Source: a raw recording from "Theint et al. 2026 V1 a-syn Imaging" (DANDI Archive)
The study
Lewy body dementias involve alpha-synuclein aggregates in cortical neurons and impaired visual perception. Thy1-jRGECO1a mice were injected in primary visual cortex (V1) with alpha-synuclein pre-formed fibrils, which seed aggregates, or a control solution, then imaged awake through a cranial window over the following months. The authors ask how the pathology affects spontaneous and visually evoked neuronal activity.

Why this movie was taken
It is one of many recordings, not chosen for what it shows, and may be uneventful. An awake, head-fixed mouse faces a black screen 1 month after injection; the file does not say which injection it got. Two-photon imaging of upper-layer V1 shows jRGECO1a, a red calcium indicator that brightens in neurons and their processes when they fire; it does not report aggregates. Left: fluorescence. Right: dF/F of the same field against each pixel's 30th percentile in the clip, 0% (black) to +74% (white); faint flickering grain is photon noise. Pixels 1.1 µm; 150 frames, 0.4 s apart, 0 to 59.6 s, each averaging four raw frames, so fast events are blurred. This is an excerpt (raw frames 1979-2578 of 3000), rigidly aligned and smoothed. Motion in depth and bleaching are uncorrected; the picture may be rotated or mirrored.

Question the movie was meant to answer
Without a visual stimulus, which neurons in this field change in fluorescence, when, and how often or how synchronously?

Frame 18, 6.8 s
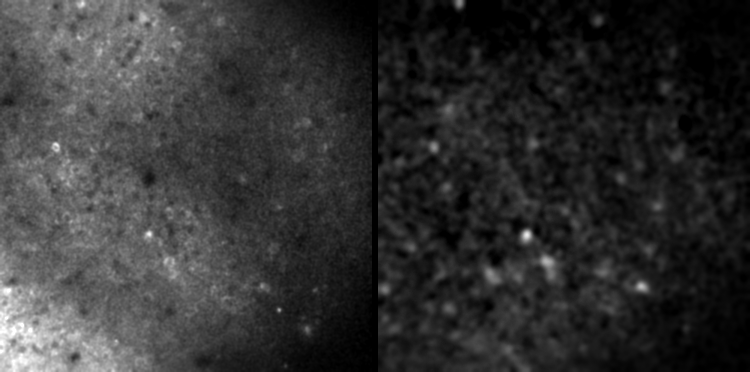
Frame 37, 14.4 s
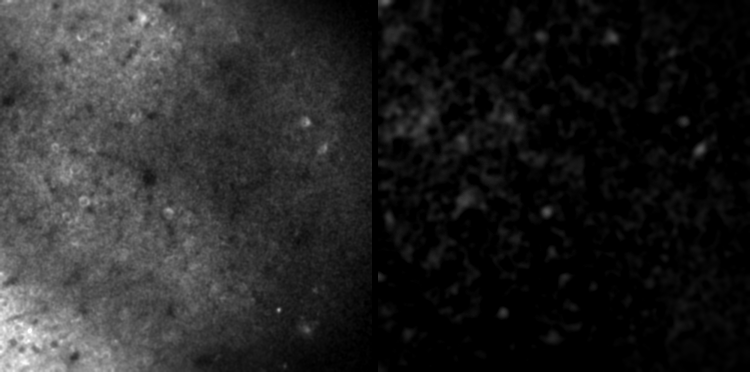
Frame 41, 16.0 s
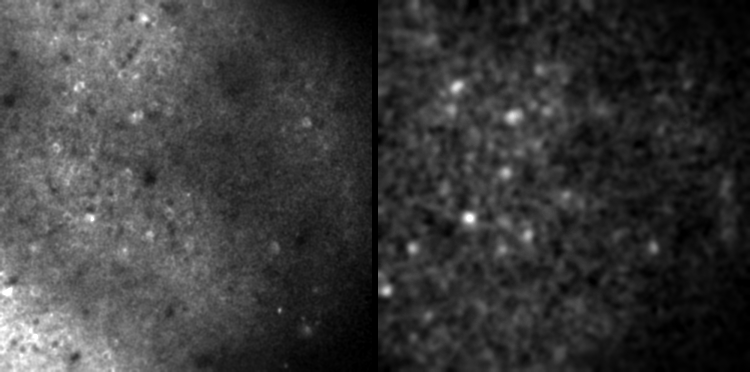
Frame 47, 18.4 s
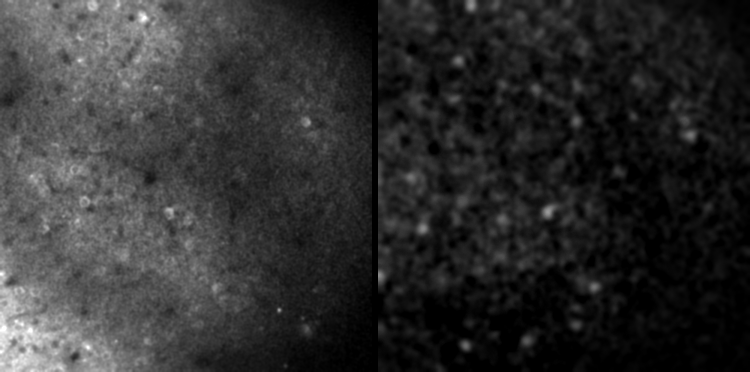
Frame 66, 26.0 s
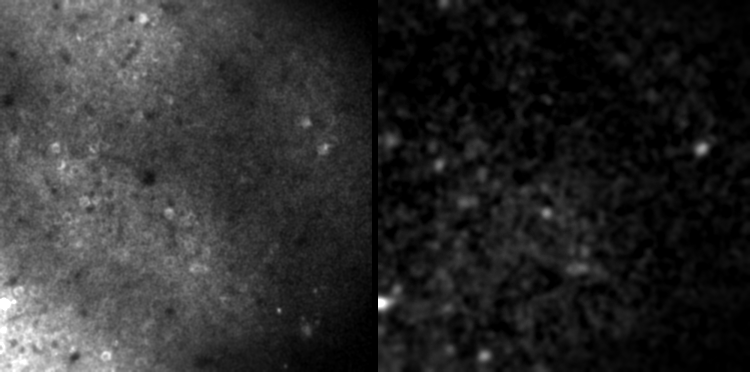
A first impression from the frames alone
One neuron appears preferentially when the local circuit is quiet. The notes treat dim-edge activity episode by episode, but on the contact sheets the same position lights up at 4.8, 15.2, 16.0, 20.4, 23.6, 25.2, 44.0, 51.2, 52.4, 57.2 and 57.6 s. Several of these (4.8, 23.6, 51.2, 57.2, 57.6 s) are near field-wide lulls, where it is one of very few cells above baseline. It is not distinct in high-neuropil frames such as 10.0, 16.8, 28.8, 38.4 and 42.0 s. This is the reverse of the general rule in this movie, that somata and neuropil fall together. A weakly population-coupled 'soloist' neuron, or one suppressed by arousal or by inhibition recruited in shared rises, would do this (inference). The main alternative is visibility: a weak, steady signal is easier to see against dark neuropil, and dF/F noise is larger where baseline light is low.

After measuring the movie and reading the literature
One neuron lights up after network lulls
In a one-minute recording of an awake mouse's visual cortex, one cell brightened mostly as the tissue around it came out of a quiet moment (9 of 13 lulls), while nearly all other measured cells rose and fell with their surroundings.

The tests that would settle this could not be run: all 3000 raw frames, with pupil and running. In the last third of this one-minute clip the effect is not significant.

Most cells here rise and fall with the diffuse glow of surrounding processes. The first reader noticed one soma near the dim edge that seemed to do the reverse. In this minute, it does. It is a real cell with about ten transients. Of 214 active ROIs it is the only one whose unsubtracted brightness falls as field-wide neuropil rises, and the only one among 18 with comparably large transients. This answers the main alternative: it is not just easier to see in the dark. Local texture is unchanged when it is bright, so a focus change is unlikely.

Timing changes the reading. The relation is strongest with neuropil 0.8 s earlier (r=-0.46). A new transient follows 9 of 13 troughs where 3.8 would be expected, and after 11 of 15 neuropil peaks it stays low (6.2 expected). But at its own peaks neuropil is below average in only 6 of 10 and deeply low in 2, so it fires coming out of lulls rather than whenever the circuit is quiet. Exceptions count: 4 troughs without a transient, 3 of 10 events without a deep dip, and a 56 s rise that starts on a high. It is only third lowest at zero lag after detrending, about 3 of 213 cells are lower against summed activity, and the correlation fades from -0.51 to -0.38 to -0.18 by thirds.

'Soloist' is not quite right either. A soma 265 µm away follows it at r=0.58, in both halves and after removing neuropil. A larger group did not survive: apart from one ROI with no clear cell outline, the other proposed partners failed out of sample.

One of five other movies has a comparable clear soma, in another mouse; four do not. The cell itself could not be found in later sessions.

Cause is untested. An opposite-sign member of an arousal or movement mode, or a cell held down by inhibition during shared rises, would both fit; cell type and injection are unknown. Cells depressed while others rise are already described in awake mouse visual cortex, so this is a new example of a known kind; what remains is the lag and the partner, in one clip. The source paper could not be read.

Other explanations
1. Independent or rhythmic firing with near-zero coupling (true soloist), about 20%. For: last third not significant, 3 of 10 events without a dip. Against: negative coupling and a replicating partner.
2. Chance alignment of about 10 events in a hand-picked cell, about 15%. Against: family-wise tests over 214 ROIs. For: short clip, fading effect, and circular-shift p values that resolve only to about 0.007.
3. Focus or movement, about 4%. Against: local texture within 60 px is the same with the cell high or low (r=0.97, equal to the 0.97 split-half control), local frame similarity against the cell r=-0.03, residual shifts |r|<0.04. Depth motion is not measured directly.
4. Visibility against dark neuropil (the first reader's alternative), about 3%. Against: unsubtracted brightness is negatively coupled and 60 dim ROIs do not behave this way.
5. Subtraction artefact, about 3%. Against: raw and 0.7-factor results agree.
6. A consequence of alpha-synuclein pathology: not testable, as the injection is not given.

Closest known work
Nearest: PMC9512619 (opened at passages): in awake mouse visual cortex, 21.3% of neurons are 'depressed' after spontaneous fidgets while others rise. Same: opposite-sign cells in spontaneous activity. Differs: aligned to behaviour, not to neuropil dips. What is left as new is only this one cell's 0.8 s lag after dips and its distant partner.

PMC6557841 (opened at passages): mouse V1 soloists to choristers; subtype I SST cells uncoupled. Differs: uncoupled rather than negatively and late coupled; the whole-cell recordings were under anaesthesia.

PMC11934222 (opened at passages): a minority of rat frontal pairs anticorrelated specifically in nonREM. Differs in state, area, method.

PMC13171287 (opened at passages): macaque V1/V4 population coupling and ON-OFF states.

PMC7224697 (opened at passages): population coupling in 15,281 mouse visual-cortex neurons; no matching passage on negative coupling was shown.

PMC5030095 (opened at passages): in darkness excitatory V1 cells are largely unresponsive to locomotion; some SST cells decrease.

Not openable: PMC6525101, PMC4449271.

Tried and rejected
Rejected: masking; ring subtraction, ROI size and detrending; laser gain (two stable bright spots follow neuropil only at slope 0.3-0.4); lateral motion; local focus change. Global fine-structure gain tracks neuropil at r=0.93, so the partial correlation of -0.52 using it is uninformative and not used. Distance does not matter: near, middle and far neuropil give lagged r of -0.45 to -0.46. Sensitivity: the same measure finds a lag-0 positive peak in most cells. A group of five partners was proposed and dropped to one soma and one unclear ROI after out-of-sample testing. Corrections to my first draft: 11, not 12, of 15 neuropil peaks; 9 new transients after 13 troughs, not 10, because one trough fell inside an ongoing event; partner distance 265, not 240 µm.

Processing: the excerpt covers 600 of 3000 raw frames, so chance and non-stationarity are real risks. Averaging four frames blurs timing to 0.4 s but cannot make one cell follow dips while its surround does not. Traces come from the fluorescence panel, not the dF/F panel with its 30th-percentile baseline. Two-photon imaging is one optical section; light from other depths adds positive, not negative, coupling.

